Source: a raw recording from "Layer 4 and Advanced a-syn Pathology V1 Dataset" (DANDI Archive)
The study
Alpha-synuclein preformed fibrils, which seed Lewy-like aggregates, were injected into mouse primary visual cortex (V1), and neuronal calcium was later imaged there in living mice. The collection covers layer 4 (Scnn1a-Cre:GCaMP8s mice, 3-6 months after injection) and an advanced stage (Thy1-jRGECO1a mice, 11-13 months).

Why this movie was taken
It is one of many runs, a spontaneous activity run 11 months after injection in a Thy1-jRGECO1a mouse; the file does not say whether it got fibrils or was a control. Two-photon imaging of jRGECO1a, a red calcium indicator in excitatory neurons that brightens when they fire and does not label aggregates. Left: fluorescence. Right: same field, rise above each pixel's 30th percentile in this clip, black 0% to white +56%; fine speckle is noise, embossed edges are tissue motion. Clip 0-59.6 s, 150 frames about 0.4 s apart, each averaging 4 raw frames (10 per second), an excerpt (raw frames 379-978 of 3000). Frames were rigidly aligned and smoothed in space and time, so very brief events are blurred. Scale not recorded; picture may be rotated or mirrored. Not chosen for its content; it may be uneventful.

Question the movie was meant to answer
Without a recorded visual stimulus, does calcium change in this field, where, when, and in isolated spots or together?

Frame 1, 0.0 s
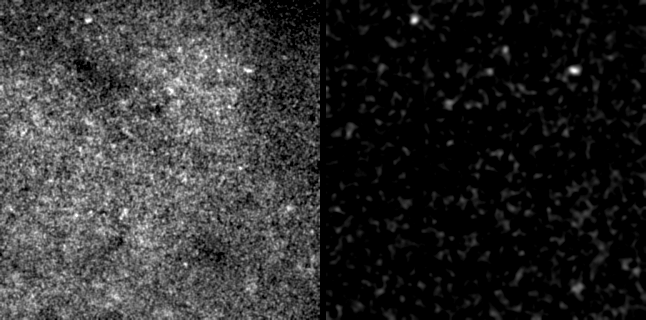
This is the visual cortex of a living mouse, where excitatory neurons carry jRGECO1a. When such a neuron fires, voltage-gated channels admit calcium, the indicator binds it and brightens, and pumps then clear the calcium over roughly a second or less. Synaptic input can also raise calcium locally in spines and dendrites. Most of the signal here comes from a diffuse, grainy felt, probably neuropil: interwoven dendrites and axons too fine to resolve. Small cell bodies are packed within it as faint rings, because the indicator fills the cytoplasm and spares the nucleus, although noise hides most of them in a single frame. The dark patches are probably blood vessels or their shadows, which carry no indicator.

Without a recorded stimulus, cortex keeps generating its own activity, shaped by recurrent connections and by arousal. The run asks whether that activity appears in single elements or across the network. Aggregated alpha-synuclein could disturb it, but this animal's treatment is unknown and aggregates are not labelled.

At this moment the network looks mostly quiet. Two compact, widely separated spots stand well above their own baselines, and both are also bright in the fluorescence. Each is nearly as long as a cell body is wide but only about half as thick, so it is probably the edge of a cell body or a stretch of thick dendrite, too large for a single bouton. The fainter specks cannot be told from noise, and one frame cannot show whether the two spots are rising, falling or briefly shifted in focus.

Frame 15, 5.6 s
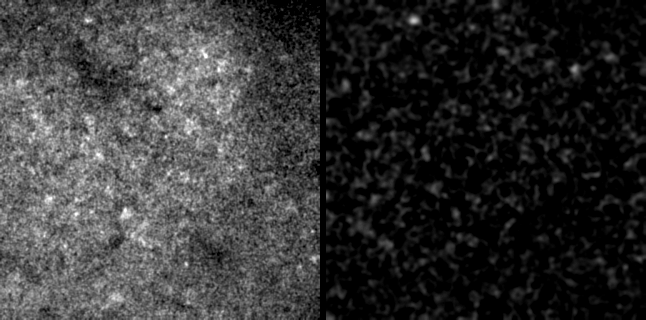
Individual elements take turns here while the wider network stays quiet, which fits sparse spontaneous firing. By 2.0 s two compact elements to one side of the starting pair have brightened. One is back near baseline by about 3 s, as expected if a short burst let calcium in and pumps then cleared it. The other, a larger body beside the lower dark shadow, stays raised for about four seconds: it dims near 3 s, peaks again at 4.8 s, then falls, so it probably fired at least twice. Another element near the edge of the field is high from about 4.0 to 5.2 s, longer than one brief burst would last.

The original two fade by about 1.6 s, brighten again between 2.0 and 2.8 s, are near baseline at 3.6 s and partly return now. They lie far apart yet wax and wane nearly together. Shared firing could do this, but small structures slipping in and out of the focal plane as the brain moves would look similar, and rigid alignment cannot correct that. A faint, broad rise in the neuropil between 2.0 and 2.8 s is gone by 3.6 s, too weak and patchy to call a network event.

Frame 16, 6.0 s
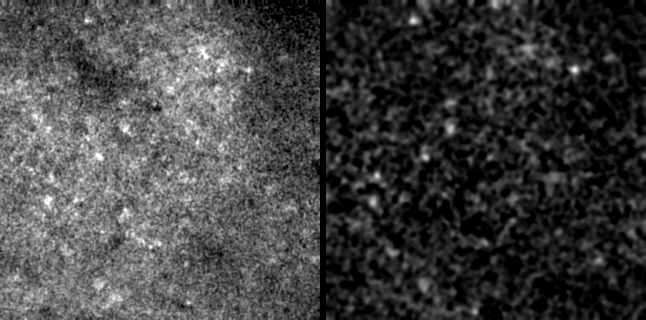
Activity now looks less like elements taking turns and more like a loosely shared rise. Within 0.4 s, several scattered compact elements in the middle and to one side of the field brighten together, one of the original pair climbs further while the other holds roughly steady, and the neuropil lifts to about 4-7% above baseline in every part of the field. Probably a brief increase in recurrent or arousal-related input is bringing some neurons to fire together, with neuropil calcium summing activity in many unresolved axons and dendrites.

Tissue movement is a serious alternative: the alignment shifted the picture at this moment, leaving a streaked border, and a few fluorescent specks fade as others appear, as a small change in focal depth would cause. Whether the rise outlasts this frame and decays at the speed of calcium clearance will help separate the two.

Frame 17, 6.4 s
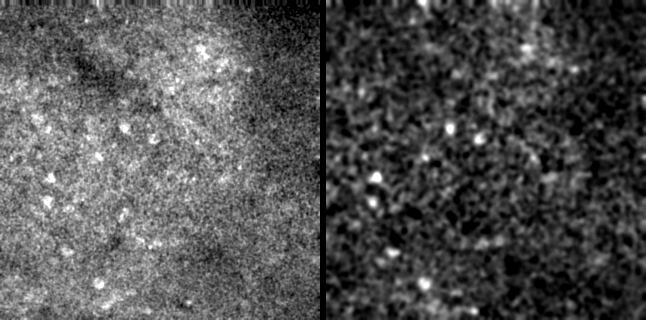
The shared rise outlasts the previous frame and strengthens, so it is no single-frame flicker. About half a dozen widely scattered, compact elements now stand far above baseline together: several already rising at 6.0 s climb further, and one beside the central element appears almost from nothing. Each is also bright in the fluorescence. The neuropil between them lifts too, to roughly 9-15% above baseline across the field. If this is calcium, many unresolved axons and dendrites are active at once, with a sparse subset of larger elements standing out above them, probably through a common input such as an arousal change.

The movement alternative has also strengthened. The streaked border has widened, showing a larger correction, and a spot in the dim margin fades as others sharpen, which a change in focal depth would produce. The two causes may coexist: in mice, body movement often accompanies arousal and changes visual cortex activity. Elements that stay bright after the tissue settles, then decay, would favour calcium; an abrupt joint disappearance as it returns would favour focus.

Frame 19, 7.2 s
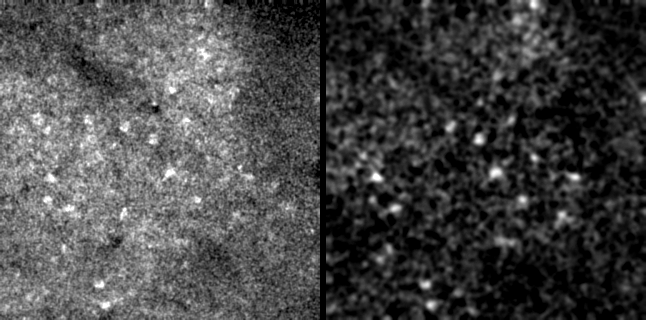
The active set is now changing membership rather than simply decaying, and much of this probably reflects a shift in which layer of tissue is in focus. At 6.8 s most of the earlier elements still hold their signal. By 7.2 s the central pair and the lower of the two side elements have dimmed to different degrees, while several others brighten toward the middle and opposite side of the field, the strongest rising from only a faint trace at 6.8 s.

Over that same step, small dark holes, probably vessel cross-sections, sharpen and the streaked border narrows. Indicator-free structures cannot change through firing, so the plane has probably moved as the tissue returns.

Even so, the outcome is mixed: the earlier elements do not vanish together. The neuropil, about 12% above baseline at 6.8 s, is still about 7% up at 7.2 s and sinks in every part of the field. That broad rise leaves room for the recruitment by common input proposed at 6.4 s, but the exchange of elements is better explained by the moving plane.

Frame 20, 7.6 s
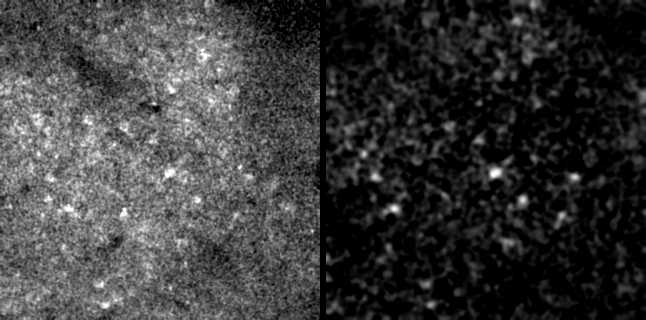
Calcium signal is now receding in most of the active set, while a few elements hold it. Within 0.4 s, the two elements between the central bright one and the vessel cross-section fall from strong to faint, and others at the side and far edge dim as well. The central element stays about as bright as before, and several neighbours beyond it and one to the side persist. The neuropil drains across the whole field, from about 7% to 2% above baseline, and no new element clearly joins.

Clearance after a short burst could produce such losses in this time, with the persistent elements either still firing or having started with more calcium. However, the dimming elements also lose contrast in the fluorescence, and the small vessel hole changes from compact to elongated, so the tissue probably has not fully settled and focus may account for part of the fall. The selective survival argues against a uniform loss of focus, but not against tilt or local distortion.

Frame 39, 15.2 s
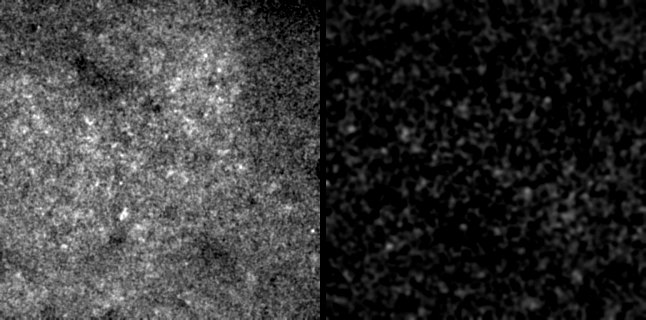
The network falls back to sparse, weak activity, then near quiet, as most of the raised calcium clears. By 8.8 s the side elements have faded to near baseline and the central one has dimmed, while one new compact element, farther toward the side of the field opposite the vessel, is strong; it is gone by 10.0 s, when almost nothing stands out. This slower, uneven loss fits the end of brief bursts, though the tissue settling probably contributed.

Single elements then return at different times: the central one at 11.2 s, and two of the earlier side elements, more weakly and with a few others, at 12.8 s, when the central one is quiet. Separate reactivation favours independent firing over one shared focus shift, but local movement remains possible. By 14.0 s and now, little exceeds noise.

The body beside the lower dark shadow, which rose strongly in the first five seconds, is now near baseline yet still shows a thin, bright core. Part of its signal is therefore steady, perhaps indicator stored in lysosomes, where jRGECO1a is known to accumulate in Thy1 lines (PMC6181368), or autofluorescence.

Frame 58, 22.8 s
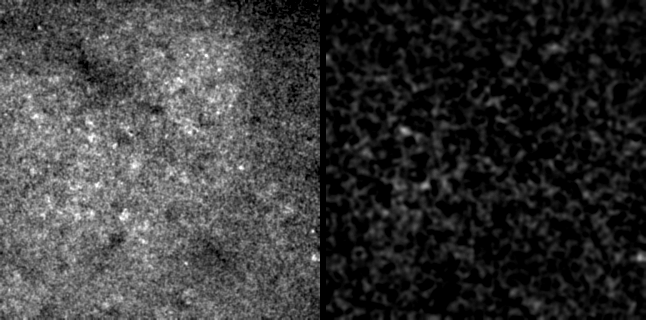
The network stays mostly quiet, and its clearest activity is one element acting alone. This compact body, off to the side of the lower dark shadow, is barely above baseline at 15.2 s, higher at 16.4 s, strong in both fluorescence and relative rise at 17.6 s, and near baseline again by 18.4 s. Repeated spikes adding calcium faster than pumps remove it, followed by clearance within about 0.8 s, would probably give this build-up and fall. The surrounding neuropil is especially dark at the peak, so no broad network activation accompanies it. A local focus change remains possible, because the vessel hole also alters shape slightly.

At 21.6 s the neuropil lifts faintly around the middle of the field, but the lift largely fades by 22.8 s, leaving two weak spots. This may be a little shared synaptic input, yet it barely exceeds the usual flicker. A small element at the extreme edge is raised at both times, though slight displacement there could mimic firing.

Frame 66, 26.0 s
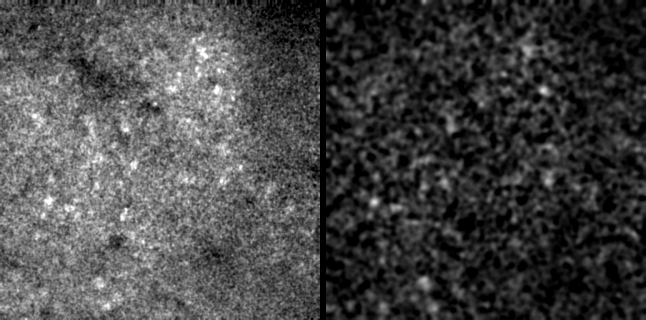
Sparse, one-at-a-time activity gives way to a broad, abrupt rise. First, a compact element near the middle of the field brightens at 23.2 s and has fallen by 24.0 s. Another, to its side, is raised at 24.0 s, strongest at 24.4 s and fading at 24.8 s, as brief calcium entry and clearance would produce. By 25.6 s only weak patches remain.

Then, within 0.4 s, neuropil rises from about 2% to 7% above baseline across the field, and several widely separated elements brighten, most of them also bright in fluorescence. It starts much as the rise at 6.0 s did, and a shared recurrent or arousal-related input could cause it by raising calcium in many unresolved processes. But the streaked border shows a new alignment correction, and the lower dark shadow tightens into a compact hole, so the plane has probably moved again. The dim margin lifts by about the same proportion as the rest; it holds some indicator too, so this neither proves nor excludes calcium. A gradual decay after the tissue settles would support calcium.

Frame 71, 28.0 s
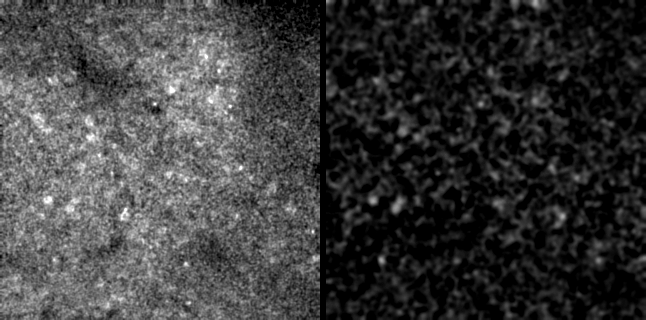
The broad rise peaks and then drains over about a second, but its compact elements now look more like the work of movement than before. The neuropil is highest at 26.4-26.8 s, about 10% above baseline, weaker at 27.2 s and near 3% by 28.0 s. Compact elements peak and fade on their own schedules: one beside the dim margin is strong by 26.4 s, holds at 26.8 s and is lost by 27.6 s; the side pair is strong from 26.8 to 27.6 s and faint now; two neighbouring elements between that pair and the upper dark shadow stand out from 26.8 to 27.6 s, most at 27.2 s.

However, about half of the elements that lit at 6-7 s, including this side pair, light again in a broadly similar order, and the fine texture of tissue without active elements returns to the pattern it had then. The brain has probably moved to the same displaced plane and back, which would stagger the peaks without any firing. The same neurons could also have been recruited again. The neuropil's rise and decay still fits a weak, roughly two-second activation, but movement accompanies it throughout.

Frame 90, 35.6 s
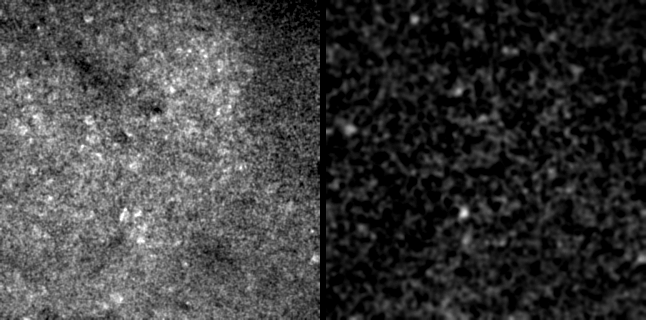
A small set of elements now carries sustained activity while the neuropil stays mostly low, so this is clustered firing more than a network-wide wave. By 29.2 s several scattered elements are strong, and neuropil lifts slightly near one edge of the tissue. By 30.4 s most have given way to a different set, including a central pair and a few elements toward the sides that also stay raised for seconds.

The pair outlasts the calcium of one brief burst, so repeated firing probably replenishes it. Its members follow different courses: one is strongest from 30.4 to 32.0 s and has weakened by 33.2 s, while its neighbour climbs by 32.0 s, holds past 33.2 s and dims only after 34.4 s, nearly five seconds in all. As the neighbour fades, the first brightens again at 34.8 s. Such different courses in close neighbours favour separate firing over a shared focus shift.

By 35.6 s both are low and a new element is raised beside the body near the lower shadow. Extra small dark holes, probably vessels, also appear, so movement may contribute to this last exchange, and possibly to the earlier one.

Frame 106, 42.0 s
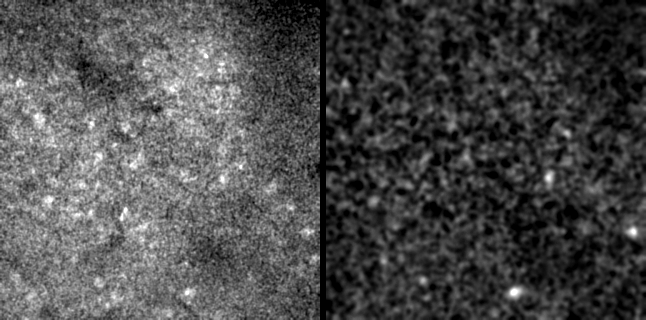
Elements again fire one after another, the network then falls nearly silent, and a new field-wide rise appears only at the end. At 36.8 s a central element and another, between it and the upper shadow, are raised. A third, beside the vessel hole, is weak then but strong at 37.6 s, when the first two have largely faded, and is lost by 38.8 s. Staggered bursts with calcium clearance fit this better than one shared focus shift, because the hole stays dark and distinct as the third rises. From 38.8 to 40.8 s little exceeds noise.

By 42.0 s neuropil is lifted by about 9% across the field, and three widely separated elements toward one side and the lower edge are strong. Shared input could do this, as proposed at 26.0 s. The lift is even and includes the dim margin, which neuropil calcium or a change in overall brightness could both give. However, the vessel hole blurs, and one of the bright spots beside the lower shadow fades, so movement probably contributes. A neuropil signal that outlasts the movement would favour calcium.

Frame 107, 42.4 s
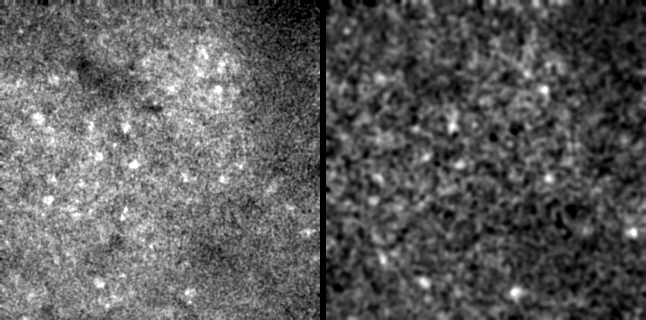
The broad rise strengthens instead of collapsing. Within 0.4 s the neuropil climbs from about 9% to 16% above baseline, and it does so almost evenly: the shadowed patches and the dim margin rise by a similar fraction, roughly 13-18%. Calcium entering many unresolved axons and dendrites could do this, since blurred neuropil signal reaches those patches too, but an even lift does not by itself point to calcium.

Compact elements join it: several in the middle of the field, one beside the dim margin and a pair toward the lower edge climb together, most of them sharper in fluorescence too. The one beside the margin and several others also lit during the lift at 26-27 s. The three already raised remain so, slightly weaker.

Movement remains a strong rival. A streaked border marks a new alignment correction, the vessel hole beside the upper shadow flattens, and the fine tissue texture moves back toward the pattern it showed at 26.4 s. Movement and shared input may occur together, and the coming decay should help separate them.

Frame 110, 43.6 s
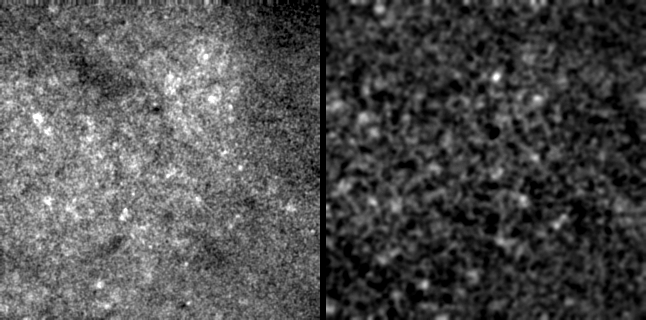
The broad rise crests and begins to drain, while compact elements turn over at their own pace. Neuropil is highest at 42.8 s, about 19% above baseline and the strongest so far, lower at 43.2 s and still about 10% up at 43.6 s. At the crest, one element toward the lower edge briefly shows a thin tail, as a dendrite or axon segment with raised calcium would, although a short stretch slipping into focus would look the same. That element, its close neighbour and the brighter one below them stay strong at 43.2 s, then fade. Another, near the vessel hole, is strongest between 43.2 and 43.6 s.

These staggered courses do not by themselves show separate firing. Many of the same elements lit at 6-7 and 26-27 s, in a broadly similar order, and the fine tissue texture repeats as well, so much of the sequence probably traces the tissue moving to one displaced plane and back. Two of the three early elements drop sharply by 42.8 s as others enter, and the vessel hole regains its compact shape as the lower shadow elongates. The neuropil rise is the better sign of shared activation, still unproven.

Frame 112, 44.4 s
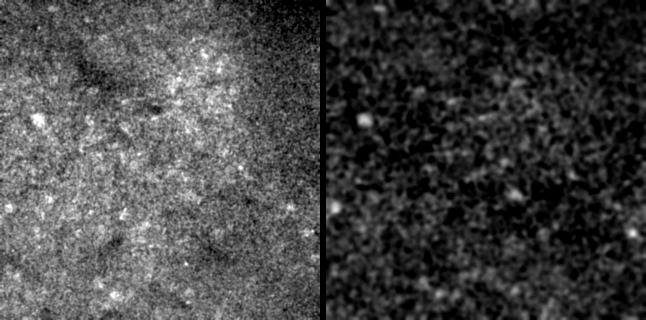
The broad rise drains further, leaving a few elements with raised calcium above neuropil that levels off at about 6% rather than reaching baseline. The element near the vessel hole, still strong at 43.6 s, is weaker at 44.0 s and lost by 44.4 s, a graded fall that clearance or a returning plane could both give.

Against this fall, one element far to the side of the vessel hole climbs steadily and becomes a rounder, brighter body, while its close neighbour fades. Continued firing could do this by adding calcium faster than pumps remove it. Two more elements, near opposite edges of the field, are strong at 44.4 s. One is new; the other is one of the three that were raised at 42.0 s, brightening again after falling to near baseline by 43.6 s.

Movement probably shapes this exchange: the streaked border disappears, the vessel hole lengthens, a small hole near the lower edge is lost and several fluorescent specks fade. The elements may therefore be firing or have moved into focus; their decay after the tissue settles would help tell.

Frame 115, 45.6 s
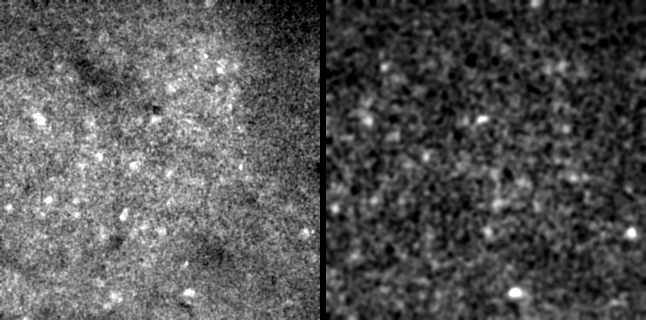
Neurons show staggered, isolated activity, and then a second strong neuropil lift builds. The two edge elements flagged at 44.4 s persist, so they were not one-frame flickers: one strengthens through 45.2 s and fades by 45.6 s, while the opposite one stays high. The rounder body dims at 45.2 s without reaching baseline and has partly recovered by 45.6 s, and a central element is lost by 44.8 s. Two others, beside the vessel hole and near the lower edge, build from 44.8 to 45.2 s and remain strong, as repeated firing could do. Both have been active before, at 37.6 and 42.0 s.

Small dark holes beside both become more distinct as they brighten, so a slight focus change could add to their rise, but the tissue texture as a whole is in its resting pattern at 45.2 s. The opposing courses of the edge elements also fit separate firing better than one uniform shift.

By 45.6 s neuropil has risen from about 6% to 12% above baseline, most in the lower part of the field. The tissue texture departs far less than in the earlier broad rises, so calcium in many unresolved processes is a better candidate here.

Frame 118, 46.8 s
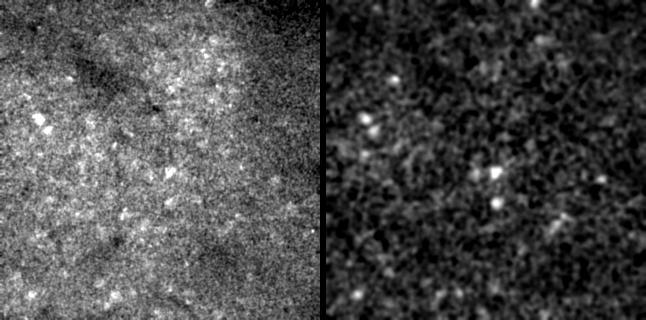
The neuropil lift crests at 46.0 s, about 16% above baseline and second only to the one at 42.8 s, then drains to about 9% now, while a set of compact elements holds its calcium signal. The tissue texture shifts much less than during the earlier broad rises, which makes this the most credible sign so far of many unresolved axons and dendrites being active together, though some movement is present.

In the middle of the field, two neighbours follow different courses: the lower jumps at 46.0 s, peaks at 46.4 s and starts to dim, while the upper climbs more slowly and is strongest now. Separate firing, with repeated spikes sustaining the later one, fits this better than one shared focus shift. At the side of the field, the rounder body stays raised and is joined by a close neighbour at 46.4 s. A short, elongated patch also appears then, perhaps a stretch of dendrite or axon.

The element beside the vessel hole fades by 46.0 s as the hole flattens, and the one near the lower edge is lost between 46.4 s and now. A change of focus may have hastened both losses, and could have brought some of the new elements into view, so their decay matters.

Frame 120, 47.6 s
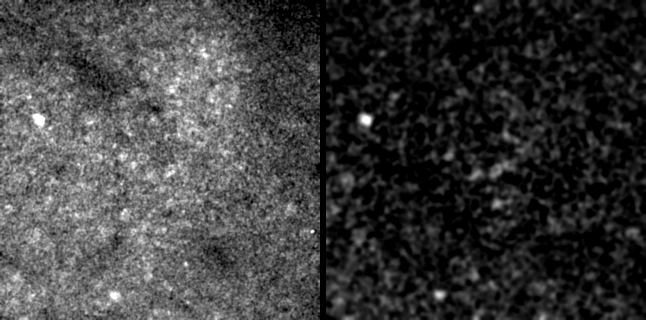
Raised calcium drains from most of the set, leaving the body at the side of the field as the main active element. The two central neighbours decline in steps: the upper is still strong at 47.2 s while the lower has already weakened, and both are much lower by 47.6 s. This graded, slightly staggered fall fits clearance after separate bursts. The elongated patch and several peripheral elements are largely lost by 47.2 s, so brief firing and loss of focus cannot be separated there. Neuropil sinks across the field, from about 9% to 3% above baseline.

The side body has now been raised for about four seconds, with only a partial dip at 45.2 s, and is still climbing, while its close neighbour fades almost at once. Repeated spikes probably replenish its calcium, although local movement could favour one over the other. The vessel hole softens and the lower shadow changes shape by 47.6 s, so focus probably adds to the later losses. One element near the lower edge, already raised at 46.0-46.4 s, rises again at 47.6 s after a partial fall, as a second burst would make it do.

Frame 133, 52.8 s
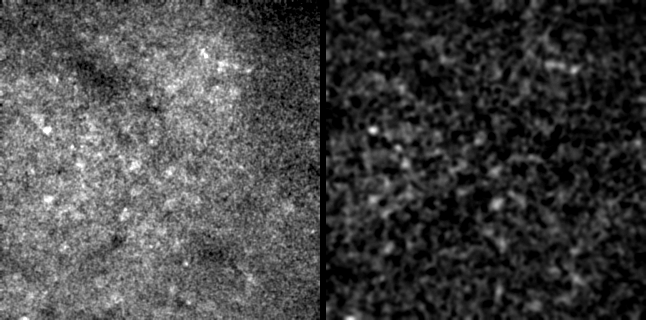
The network drops back to sparse, one-at-a-time activity, nearly silent by 50.4 s, before a weak, widespread lift begins. The side body's calcium signal is clearly lower at 48.4 s and lost by 49.2 s, a graded fall that fits pumps clearing calcium once repeated firing stops. An element at the same edge of the field is strong at 48.4 s and weaker at 49.2 s, when another near that edge is briefly high. A central element then stands almost alone at 51.2 s and is faint by 52.0 s, as a short burst would leave it.

Neuropil begins to lift in patches at 52.0 s and more broadly by 52.8 s. A compact element near the side body's former place brightens with it, and a short, broken line appears beside the dim margin, perhaps a dendrite or axon segment. Weak shared input could do this, but the vessel hole flattens and blurs over the same period, so focus may contribute. An element at the extreme lower edge comes and goes from 49.2 s, where slight displacement could mimic firing.

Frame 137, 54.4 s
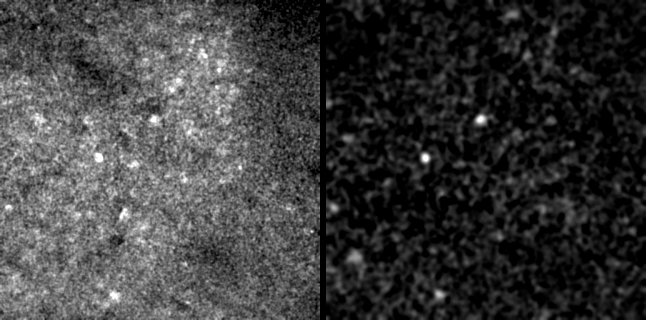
The weak, widespread lift drains over about a second, and the network returns to a few separately active elements. Neuropil is highest at 53.2 s, about 8% above baseline, then sinks in steps to about 3% by 54.4 s. By its crest the tissue texture has already returned close to its resting pattern, so the neuropil signal outlasts most of the movement, as calcium would. During the crest and early fall, three elements in a row near the middle of the field are raised together, with an elongated patch continuing the line at 53.6 s. They may be parts of one dendrite carrying calcium, or separate processes; all are faint by 54.0 s.

Others follow their own courses. An element near the lower edge jumps at 53.6 s, holds, and is clearly weaker now, as a burst followed by clearance would leave it. Two more, one in the middle and one beside the vessel hole, appear at 54.0 s and stay strong as neuropil falls. Both have fired before, the central one at 51.2 s and the other at 45.2 s.

The lower shadow tightens into a compact hole over the same period, so focus may have helped to reveal them, but the wider tissue is now at rest and firing is the simpler reading.

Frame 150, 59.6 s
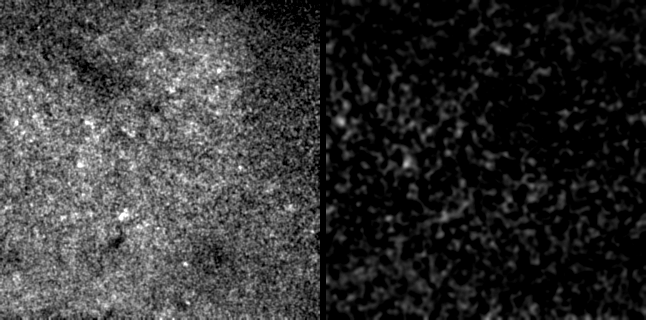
The network ends the clip in sparse, one-at-a-time activity. Both late arrivals, the central one and the one beside the vessel hole, are faint by 55.2 s, and by 56.0 s almost nothing stands out. Clearance after brief bursts would do this within 0.8 s; the vessel hole widens and the lower shadow blurs in the same step, so a slight local change of focus may have added to the loss.

Single elements then take turns: a small cell body between the vessel hole and the dim margin is clearly raised at 56.8 s and gone by 58.0 s, when another below the upper shadow peaks. That one is weak by 58.8 s, a graded fall that fits clearance. At 59.6 s only weak spots rise above a grainier background, and neuropil stays low.

The body beside the lower shadow keeps its bright core with only a slight rise, as a neuron with some steady, stored indicator would between bursts. Overall, calcium changes mostly in isolated elements. Of the broad lifts, those that the tissue movement explains least, at 46.0 and 53.2 s, are the best candidates for shared activation.

